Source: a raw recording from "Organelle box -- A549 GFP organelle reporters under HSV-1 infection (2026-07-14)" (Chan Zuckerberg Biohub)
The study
Live human lung adenocarcinoma cells (A549), each well carrying one GFP-tagged organelle marker, are left uninfected or given mCherry-tagged herpes simplex virus 1 (HSV-1) at MOI 3 and imaged on a spinning-disk confocal.

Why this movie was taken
It is one field of many in a collection pairing organelle reporters with infection; nobody chose it for what it shows, and it may be uneventful. This is infected well C5. Top left: GFP-tagged PNPLA2, a lipid-droplet marker, as a maximum projection that may not span the cells' whole depth. Top right: label-free phase reconstructed from brightfield, one plane. Bottom left: the virus's mCherry, which fills infected cells, one plane. Bottom right: Hoechst (DNA), one plane. Six frames, at 0, 3, 6, 9, 12 and 15 h after virus was added; cells can move, divide or detach unseen between frames. 0.351 µm per pixel. Fluorescence is reduced in size and shown at gamma 0.7 with fixed contrast; the brightest parts can saturate. No correction for bleaching, drift or focus. Uninfected wells A5 and B5 were filmed with the same marker.

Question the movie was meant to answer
Do the PNPLA2 signal, cell shape, nuclei and viral mCherry signal change over 15 h after virus is added, and if so when and in which cells?

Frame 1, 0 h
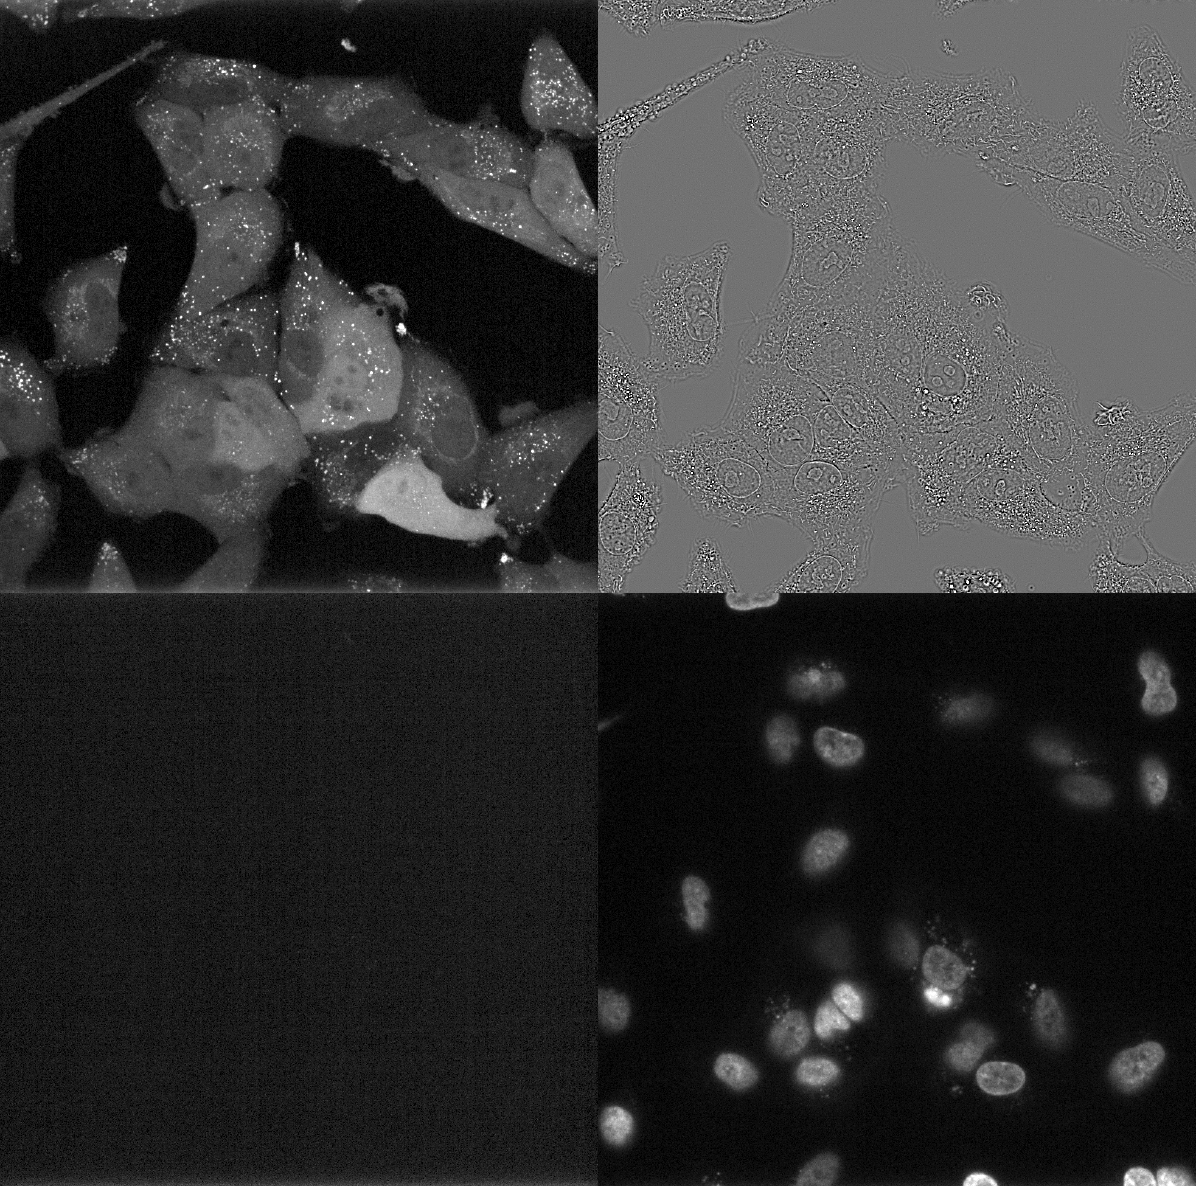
These A549 cells, a lung adenocarcinoma line with alveolar type II-like traits, store neutral lipid in droplets that bud from the ER. PNPLA2 (ATGL) sits on droplet surfaces and makes the first cut in triglyceride, releasing fatty acids for energy, membranes and signalling. HSV-1 will test this system: in other work, the virus delivers its genome to the nucleus, expresses genes in waves, builds nuclear replication compartments that displace host chromatin, and rounds cells up. Its mCherry reports viral gene expression, so it lags entry.

At 0 h the cells look healthy and show no sign of infection: mCherry is at background, which cannot tell us whether virions have already bound. The cells lie flat in connected islands, with oval nuclei and distinct nucleoli. PNPLA2 marks scattered puncta, probably droplets, over a diffuse pool; a few cells also show a faint perinuclear rim, perhaps ER or nuclear envelope. Neighbours differ widely in both puncta and diffuse signal, and the brightest cell shows almost no distinct puncta, so expression probably varies and each cell needs its own baseline. In the brighter cells the nucleoplasm also glows around darker nucleoli, suggesting some soluble fusion or free GFP. A few nuclei have small Hoechst-positive specks or a bright clump beside them, so such bodies predate any viral effect.

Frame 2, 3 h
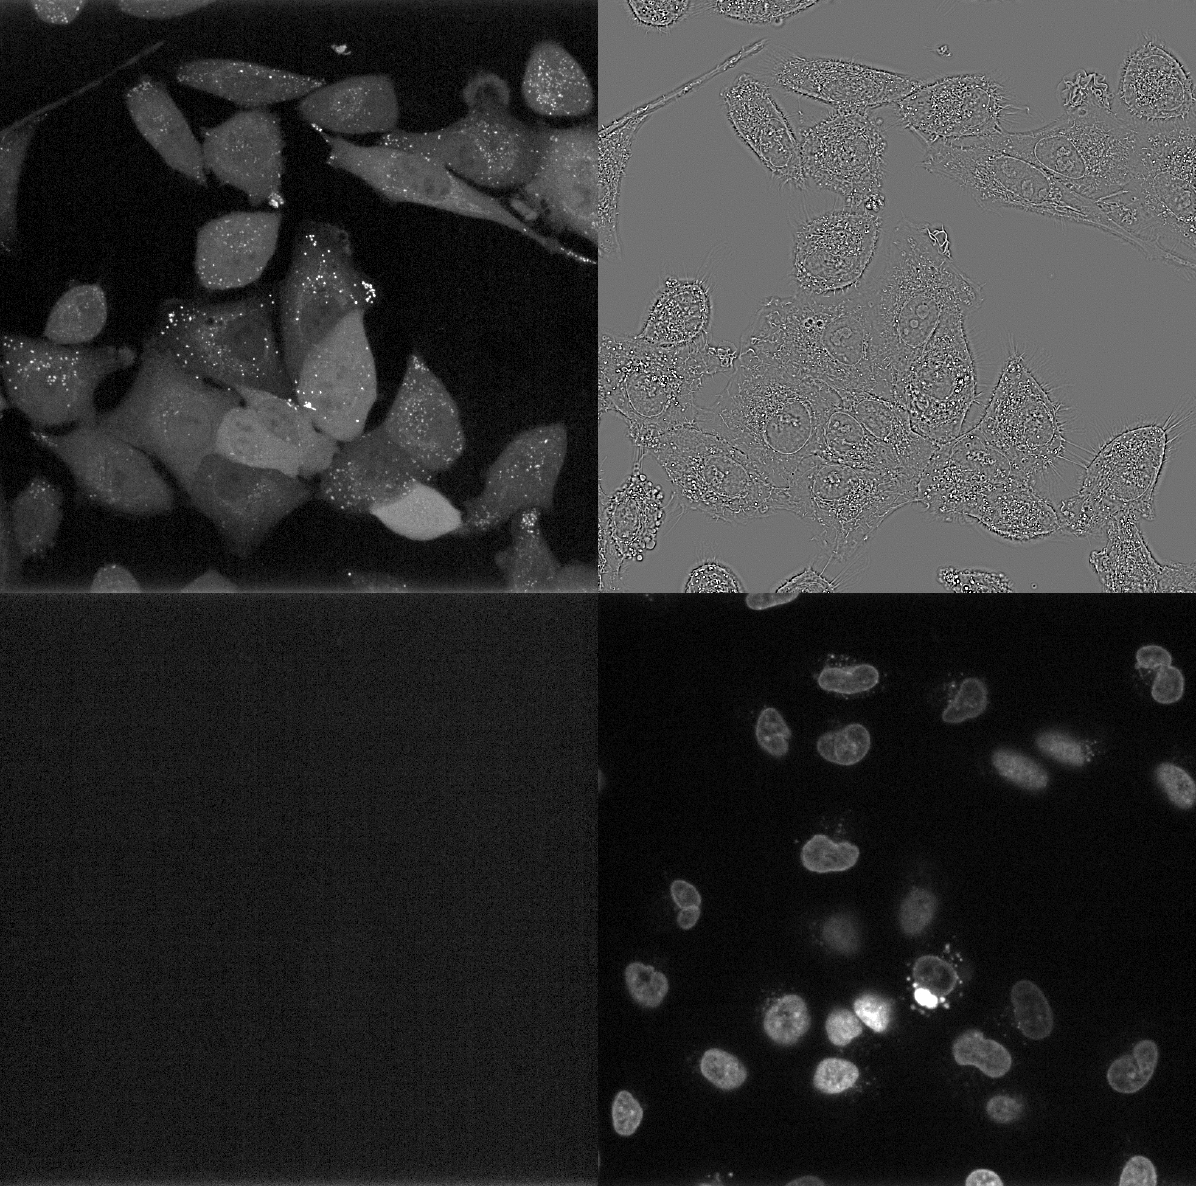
Many cells are contracting and letting go of their neighbours before almost any mCherry is detectable; only the large central cell shows a possible trace, at the limit of detection. The upper island has broken into separate spindle-shaped or compact cells. Fine fibres fringe their edges in phase, probably retraction fibres left where the membrane pulled back from lasting adhesions. The brightest PNPLA2 cell has also drawn in its tail, while several cells in the lower island stay flat, so the response is uneven.

Several nuclei are now indented or lobed, with brighter Hoechst rims. Losing spread tension could let the nuclear envelope fold; early chromatin margination is possible, but the nuclei were also less sharply focused at 0 h. Uninfected cells with the same marker kept spreading over these 3 h under the same imaging, which argues against imaging stress alone. An early HSV-1 effect on adhesion and the cytoskeleton is therefore likelier, although exposure to the inoculum itself is not excluded.

PNPLA2 puncta persist in most cells but are fewer and dimmer, with their summed signal per cell area down by roughly 40%. Uninfected fields lost about 25 to 40% in the same interval, so this early loss cannot be assigned to the virus.

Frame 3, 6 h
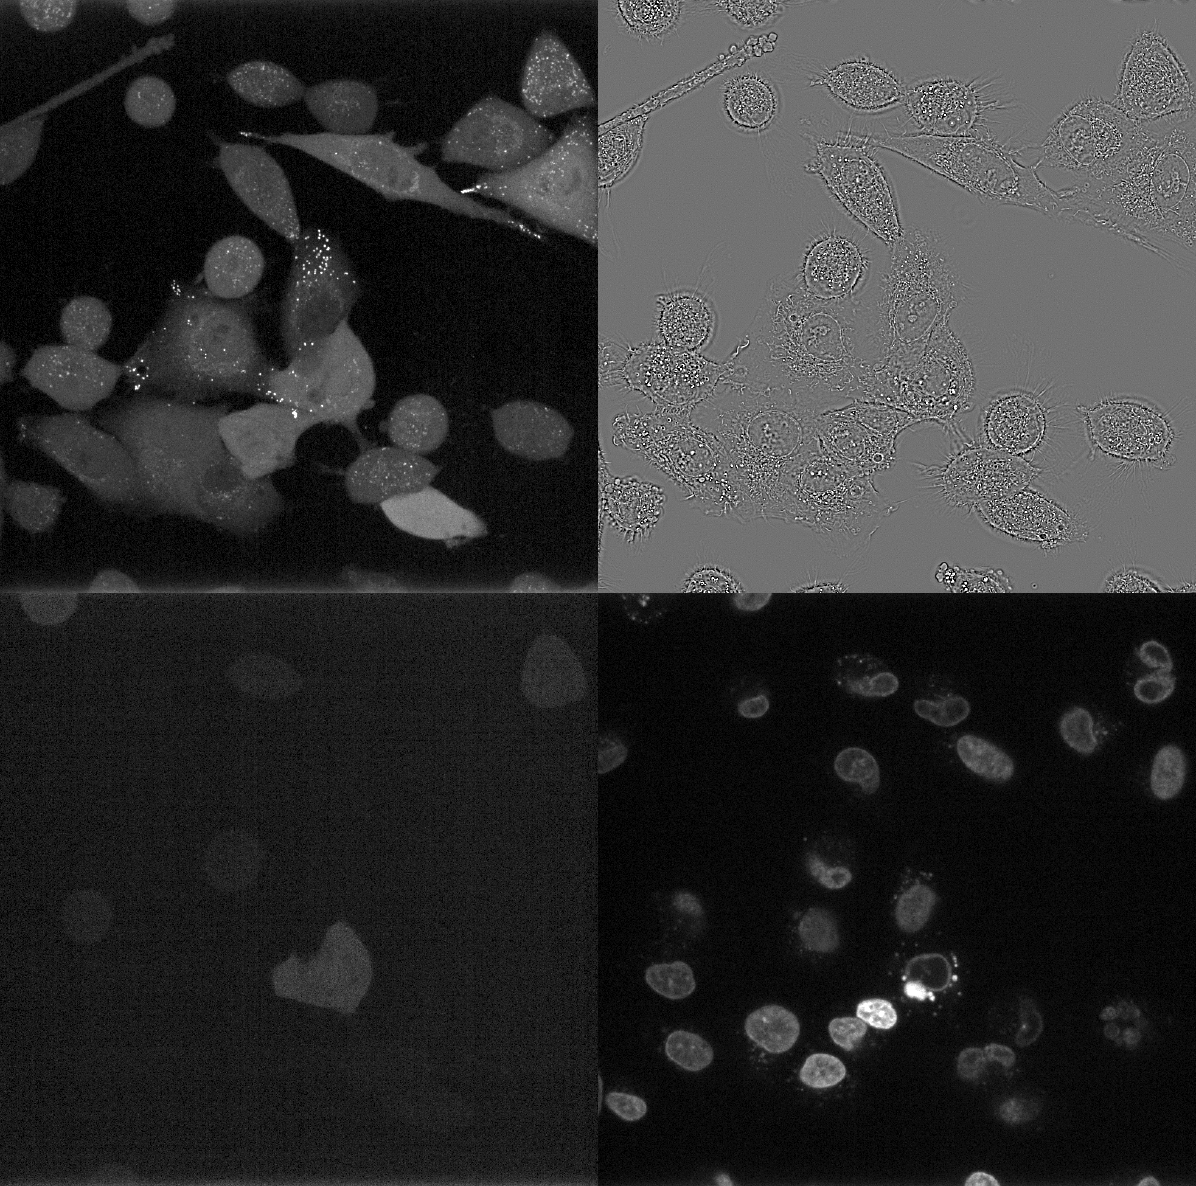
HSV-1 gene expression has crossed the detection threshold in some cells: mCherry fills the central cell and is fainter in about half a dozen others, including compact cells and two fully rounded ones. This spread may reflect differences in genome dose, entry time or events inside the nucleus; in Vero cells infected at MOI 5, the onset of an HSV-1 mCherry reporter also varied by more than 3 h (PMC5671993). The central cell's Hoechst signal now forms a thin rim around a darker interior, suggesting replication compartments pushing chromatin outward; the clump beside it was there earlier.

Rounding does not track reporter level. The central mCherry-positive cell has spread again, while other rounded cells show no clear mCherry. One compact mCherry-negative cell has a nucleus split into several lobes. Such cells may be infected below detection: uninfected fields gain cell cover over the same 6 h, whereas cells here keep contracting. Much of the lower island stays flat, with oval nuclei and little mCherry.

PNPLA2 puncta look smaller and dimmer in several contracted cells but remain bright in two flat central cells. Uninfected cells lose about as much punctate signal by 6 h, so bleaching or culture conditions can explain much of it without virus-driven lipolysis; taller cells may also extend beyond the projection.

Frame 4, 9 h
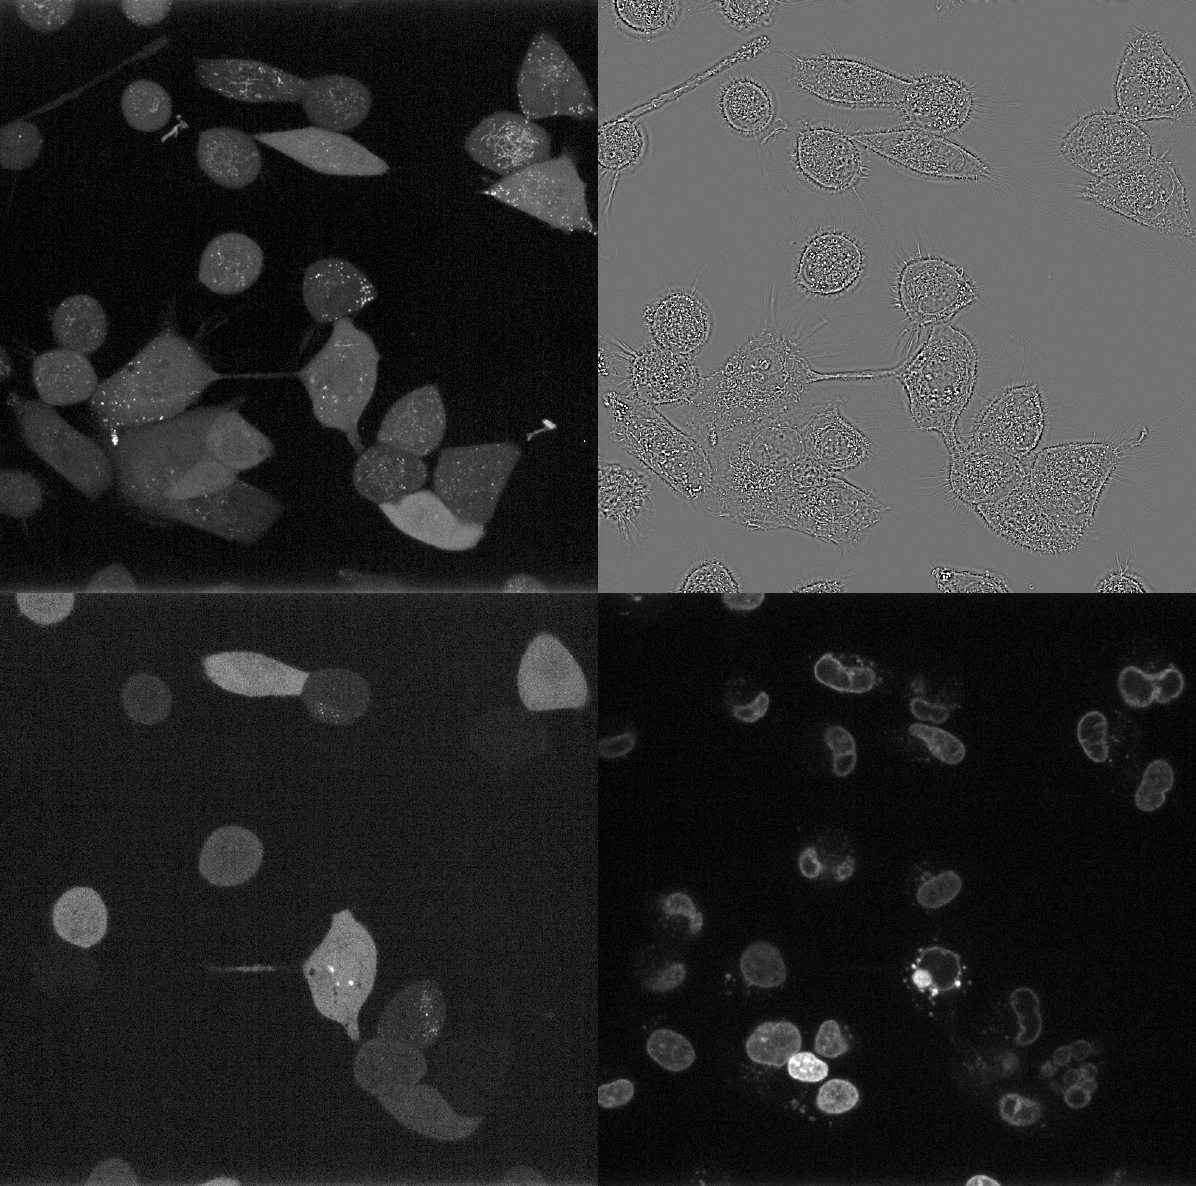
Viral gene expression is now climbing steeply. Background-corrected mCherry is about fourfold higher in the central cell and more than tenfold higher in the upper-left spindle cell; a rounded cell and an upper-right cell also approach the central one, and others are newly detectable. Many of the positive nuclei, lobed or not, have thin Hoechst rims around darker interiors: about half of the measurable nuclei are clearly rim-bright, against at most a tenth in uninfected fields. This fits growing replication compartments. Similar rims in mCherry-negative contracted cells fit infection below detection, but do not prove it.

Bright mCherry bodies have appeared inside nuclei: a few in the central cell and a fine scatter within the Hoechst rims of two weaker cells. The viral mCherry is thus concentrating where HSV-1 copies its genome and builds capsids; whether these are assembly sites or aggregates depends on which protein carries the tag.

The central cell has pulled away from its flat neighbour, leaving an mCherry-containing tether; the neighbour stays negative, so no transfer is visible. The cell with the multilobed nucleus has spread again and is now just mCherry-positive, so its nucleus is not simply apoptotic debris. Much of the lower island remains flat and negative.

PNPLA2 puncta persist, clustering to one side of a newly rounded cell and looking string-like in some mCherry-positive cells. Projection depth limits counting.

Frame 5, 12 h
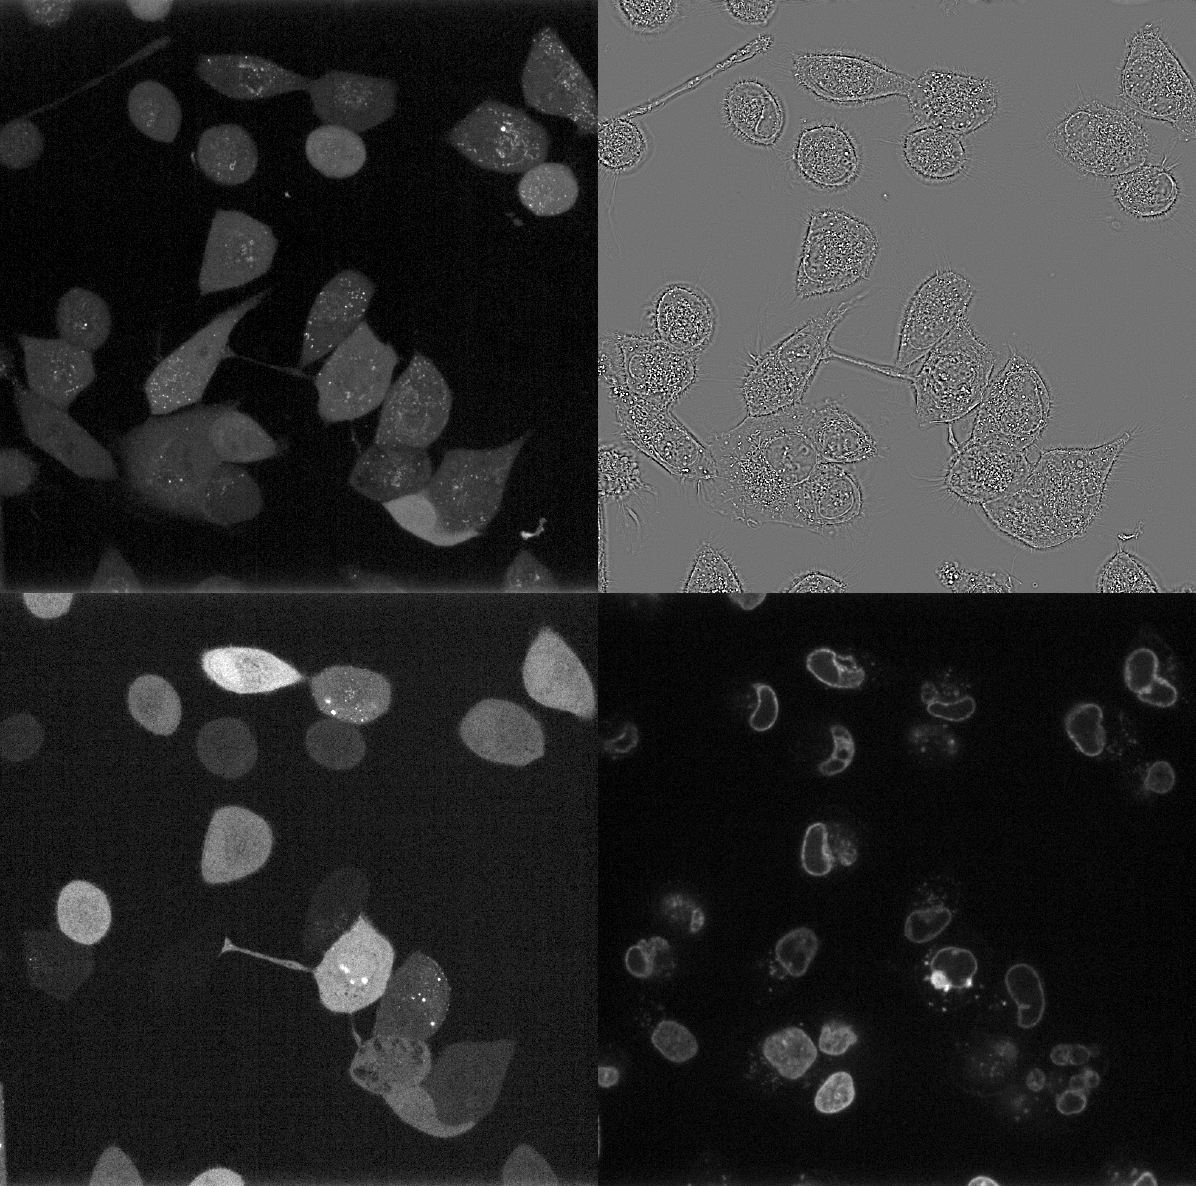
Viral gene expression has now reached most contracted cells, and the early positives continue to strengthen. The upper-left spindle cell has become the brightest, its upper-right counterpart has gone from barely detectable to strong, and two compact upper cells have just turned positive, as has the cell above the central one. The spread cell with the multilobed nucleus has strengthened, supporting the idea that some altered cells were infected below detection. The central cell's tethered neighbour has narrowed to a spindle and is just detectable.

Thin Hoechst rims around darker interiors now mark about two-thirds of the measurable nuclei, against at most 6% in uninfected fields, consistent with expanding replication compartments. The mCherry bodies persist inside several nuclei, some now larger and against the rim. One rounded cell shows mCherry-excluding patches in its cytoplasm, perhaps vacuoles or organelles in this plane. Shape remains reversible: one mCherry-positive rounded cell has spread, while two spindle-shaped or flat upper cells have rounded, one still negative. Most of the lower island remains negative, although a small cell with a bright nucleus is gone, probably detached or moved.

PNPLA2 puncta persist, lying near the nucleus in some positive cells, as expected when cytoplasm contracts around it. Diffuse signal has dimmed in several cells, including mCherry-negative ones, and uninfected fields dim somewhat too; host shutoff cannot be separated from bleaching or shape change.

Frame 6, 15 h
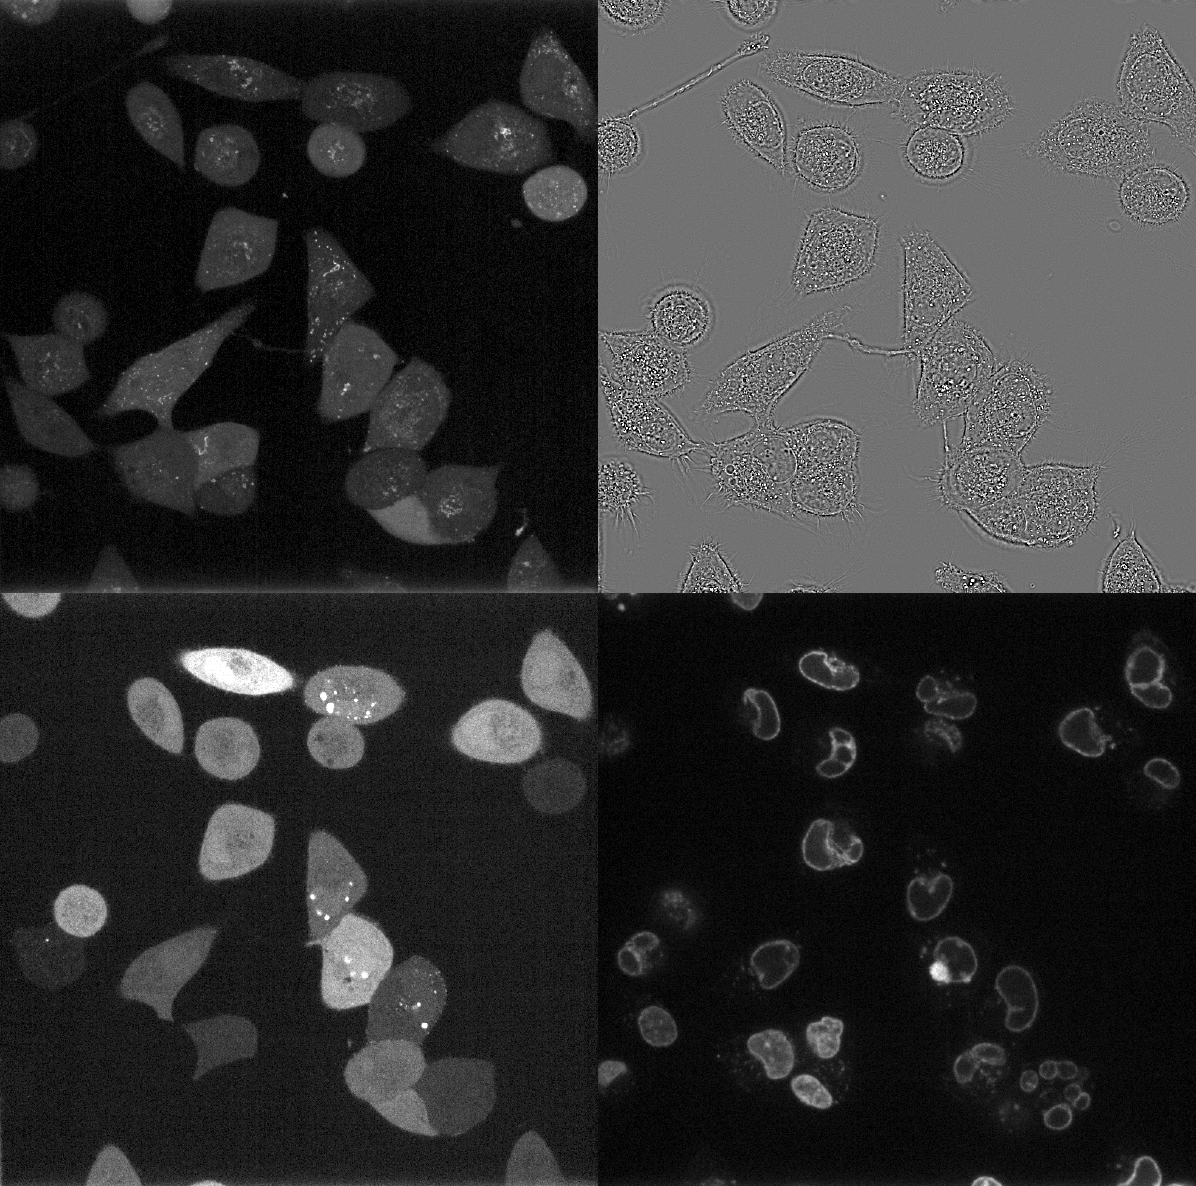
Viral gene expression has now reached the late responders. The central cell's spindle-shaped neighbour, barely detectable before, is clearly mCherry-positive, and its nucleus has gained a sharper rim and an indentation. One lower-island cell and a rounded cell at the right are newly positive, while two rounded upper cells and the cell above the central one have strengthened. Slow primary infection or spread from early cells could explain this; the shared tether does not establish transfer.

The large flat lower-island cell has narrowed, opening a gap, and its nucleus has indented while still mCherry-negative. Contraction again precedes the detectable reporter. An oval upper cell has re-elongated, and no positive cell has visibly lysed.

The bright mCherry bodies in a few positive cells have grown and fewer, larger ones now sit inside the nucleus, many against the Hoechst rim. That place argues against lysosomes and fits merging assemblies of tagged viral protein at the chromatin edge. In other work, a badly tagged small capsid protein, VP26, forms nuclear aggregates that trap capsids (PMC3432071), but the tagged protein here is not stated.

PNPLA2 puncta sit beside nuclei in several positive cells, yet across the field they lie no closer to nuclei than the shrunken cytoplasm does, so contraction alone could bring them there. Their punctate signal per cell area is about a third of its starting value, but uninfected cells lost about as much. Diffuse signal has dimmed further, again in mCherry-negative cells too.

